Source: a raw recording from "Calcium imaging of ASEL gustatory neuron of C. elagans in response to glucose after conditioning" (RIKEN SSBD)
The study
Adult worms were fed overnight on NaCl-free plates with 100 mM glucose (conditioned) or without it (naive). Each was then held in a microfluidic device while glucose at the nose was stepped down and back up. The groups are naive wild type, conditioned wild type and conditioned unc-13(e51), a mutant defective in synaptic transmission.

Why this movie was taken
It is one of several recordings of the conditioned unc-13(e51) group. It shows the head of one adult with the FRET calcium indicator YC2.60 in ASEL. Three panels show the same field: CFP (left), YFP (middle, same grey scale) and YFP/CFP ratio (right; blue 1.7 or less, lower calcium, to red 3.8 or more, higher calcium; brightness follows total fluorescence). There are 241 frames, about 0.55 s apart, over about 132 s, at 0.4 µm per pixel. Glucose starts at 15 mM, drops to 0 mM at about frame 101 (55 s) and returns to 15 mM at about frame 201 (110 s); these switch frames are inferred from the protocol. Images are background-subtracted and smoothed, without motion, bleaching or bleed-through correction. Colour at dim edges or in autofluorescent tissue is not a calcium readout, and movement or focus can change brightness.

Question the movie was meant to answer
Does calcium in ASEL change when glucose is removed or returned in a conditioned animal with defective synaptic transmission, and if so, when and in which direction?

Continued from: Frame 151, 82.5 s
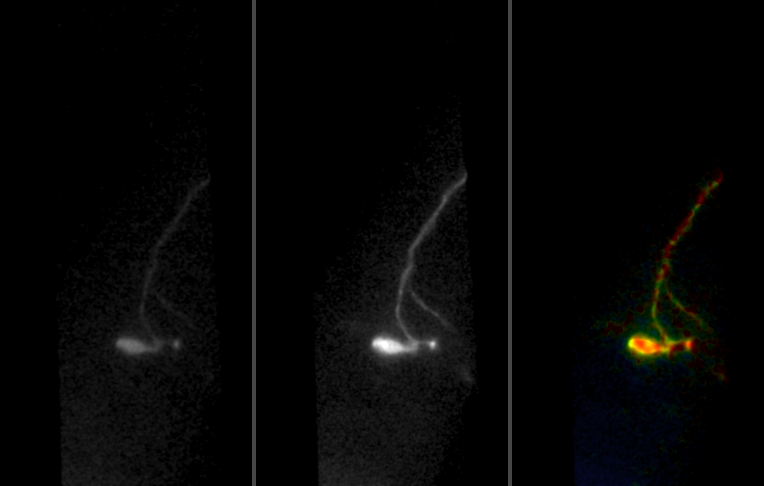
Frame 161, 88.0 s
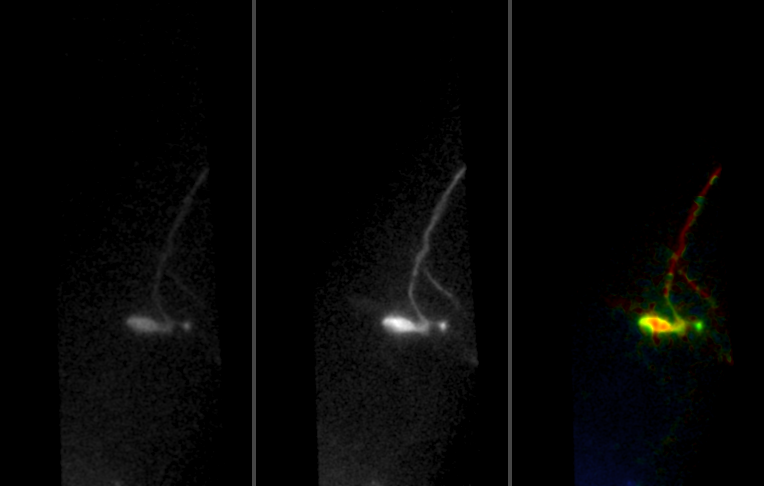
ASEL's calcium dips and then rises again under 0 mM glucose, so what I called a plateau at 82.5 s was only a pause between swings. The soma ratio falls from the upper part of the scale to about mid-scale by 85.2 s, then returns by 88.0 s to nearly its starting level. The swelling and lower dendrite fall too, while CFP becomes clearer in the dendrite, as expected when YC2.60 releases calcium. Clearance probably outpaced entry briefly before voltage-gated channels reopened. Even the trough stays well above the pre-switch baseline, which favours sustained excitation after glucose removal, with oscillation on top.

The head is almost still during the fall and early recovery, so movement is unlikely to drive either; it slides toward the nose mainly after 86.3 s. The swelling stays near mid-scale at 88.0 s while the soma recovers. That could be a local calcium difference, but imperfect CFP–YFP overlap in so small a moving structure is as likely.

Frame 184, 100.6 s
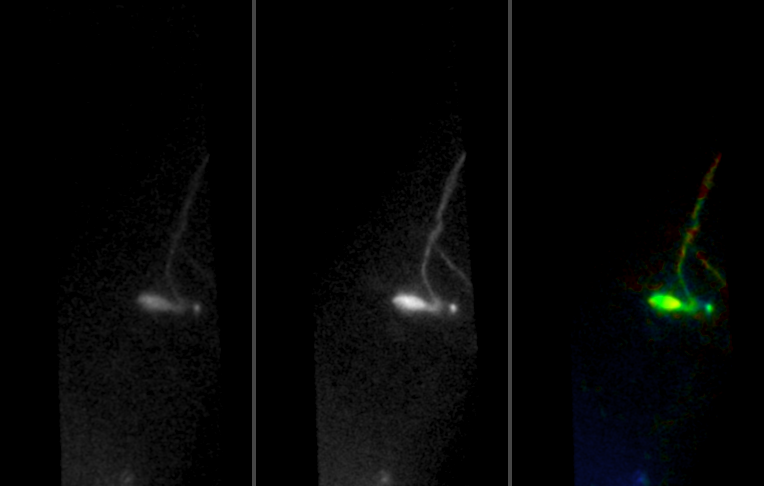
ASEL's calcium reaches another peak under 0 mM glucose and then falls abruptly, well before the sugar is due back at about 110 s. The soma ratio climbs from 88.0 s to near the top of the scale around 92 to 94 s, drops steeply to about mid-scale by 97.4 s, then wavers around that level and is turning upward again at 100.6 s. The swelling and lower dendrite fall with it. By 100.6 s, CFP in the soma is slightly brighter than at 88.0 s while YFP is dimmer, as expected when YC2.60 releases calcium. Many voltage-gated channels have probably closed, though mid-scale calcium, still above the pre-switch baseline, suggests some continuing entry. The decline cannot be a response to glucose return if the inferred timing is right; another oscillation or partial adaptation could explain it, and the upturn at the end favours oscillation.

The swelling rejoins the soma's rise by 90.2 s, so its low value at 88.0 s was at most a brief difference. The head slides slowly toward the nose through both rise and fall, without a retraction, weakening the link between high calcium and retraction.

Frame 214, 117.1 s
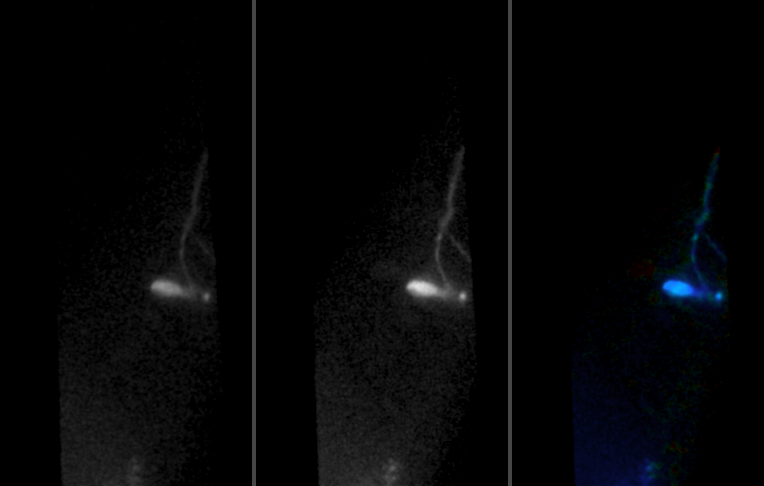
ASEL's calcium peaks twice more under 0 mM glucose, then falls to low levels around the time the sugar should return at about 110 s. The soma climbs to the upper part of the scale at about 102 s, dips close to mid-scale by 104.5 s, and peaks again at 106.7 s, so the earlier decline was another oscillation rather than lasting adaptation. It is back near mid-scale by 109 s, lifts briefly at 110.0 s, then falls without rebounding to near the low end by 114.4 to 117.1 s, the last part more slowly. The swelling and dendrite fall too. CFP brightens while YFP dims, as expected when YC2.60 releases calcium.

The fall starts before the inferred return, but until 110 s it goes no lower than the earlier troughs and could be one more oscillation. Only after that does calcium drop below every trough since the surge, which fits glucose letting voltage-gated channels close while pumps clear the calcium. In three other recordings of this group the fall begins between about 103 and 109 s, so loose timing or adaptation under 0 mM may also play a part.

The head moves only slowly, mostly toward the nose, so movement is unlikely to explain the fall.

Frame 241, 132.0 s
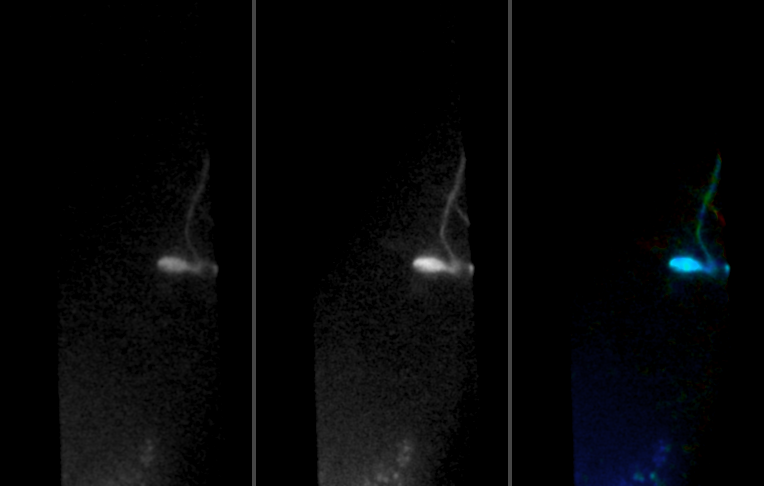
ASEL stays at low calcium for most of its last 15 s under restored 15 mM glucose, with only a small rise at the end. The soma lifts slightly by 119.9 s, then stays near the low end through 127.0 s, at the same level as just before glucose was removed, which argues against drift or bleaching as the cause of the earlier elevation. Peaks under 0 mM came irregularly, about 4 to 12 s apart; none follows the one at 106.7 s for the remaining 25 s. That silence strengthens the case that glucose keeps ASEL's voltage-gated channels less active, although the fall began before the inferred return.

By 129.8 to 132.0 s the soma climbs slightly, with CFP dimmer than at 117.1 s and YFP little changed. Spontaneous activity may be resuming, but the head slides toward the nose meanwhile, so focus may contribute; the swelling reaches the edge of the visible field and is hard to judge.

Overall, this conditioned unc-13 animal shows higher, oscillating ASEL calcium after glucose removal and low calcium after return, probably without needing normal synaptic transmission. Spontaneous transients and loose timing prevent one recording from proving it.

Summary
ASEL sends a dendrite toward the nose, where its cilium samples the fluid; YC2.60 reports the calcium that probably enters mainly through voltage-gated channels. Under 15 mM glucose, ASEL rests at low calcium but is not silent. It shows three transients without a glucose step, peaking near 8, 19 and 35–37 s, the last reaching somewhat below mid-scale (ratio about 2.5), and returns low by 46–47 s.

Just after glucose should drop at 55 s, calcium climbs from about 58 s to just above mid-scale by 62 s (about 2.8), falls back by 67 s and rises as high again at 70 s. It then surges from about 73 s into the upper part of the scale, with peaks near 75, 82, 92–94, 102 and 107 s (about 3.3–3.7) and partial dips between them. Soma, swelling and dendrite broadly change together, and CFP often dims while YFP holds, as expected when the sensor binds calcium. Calcium starts falling before the inferred return at 110 s, drops below all the dips since the surge only after it, is near its low end by 114–117 s, and rises slightly after about 129 s. Pumps and exchangers presumably clear it.

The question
Partly. After glucose removal, ASEL calcium rises: from low across 55 s to above every earlier swing by about 60 s, and far above from 74 s, with the troughs after that staying at mid-scale or higher. It is low at 114–127 s, after glucose return, at the level seen just before removal. The direction is therefore up on removal and probably down on return, which suggests that ASEL responds without normal UNC-13-dependent transmission. Three other recordings of this group agree: each climbs steeply at about 54–56 s and is low again at the end. ASE responses to NaCl are likewise reported to survive loss of UNC-13 [PMC6401061].

The timing is less clear. Here the first rise comes about 3 s after the inferred switch and reverses, the large surge comes about 20 s late, and the final fall begins by 108 s. In the other three the fall starts at about 103–109 s, so loose timing or adaptation may contribute. One animal with inferred switch times cannot exclude coincidence. A naive wild-type recording also rises at about 55 s, so removal can excite ASEL without conditioning, but these few movies do not show what conditioning or the mutation changes.

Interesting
1. ASEL fires calcium transients at constant glucose despite impaired synaptic transmission. This suggests intrinsic excitability, though light, strain, gap junctions or neuropeptides could contribute. They are not special to the mutant: a naive and a conditioned wild-type recording show large ones before the step, while one unc-13 recording has an almost flat baseline. Confidence: fairly high for the transients, low for the cause. Test: long recordings without a step, at varied light intensity, in unc-13 combined with unc-31 or innexin mutants.

2. After removal, calcium peaks recur irregularly, about 4–12 s apart, against roughly 11–13 s between the earlier onsets. Glucose removal may make ASEL's existing transients larger and more frequent rather than start a new activity; ASEL's EGL-19 channels support regenerative depolarization [PMC6401061]. Confidence: low to moderate, with few cycles. Test: longer steps at several concentrations, spectral analysis, and egl-19 or unc-2 calcium-channel mutants.

3. Head retractions follow several rises (about 7, 19, 40 and 75 s), but not the peaks at 62, 70, 92–94, 102 or 107 s. Shared activity or residual muscle contraction could link them. Confidence: low, since lags vary and the head may slip. Test: immobilize muscle, activate ASEL optogenetically, and image muscle calcium together with ASEL.

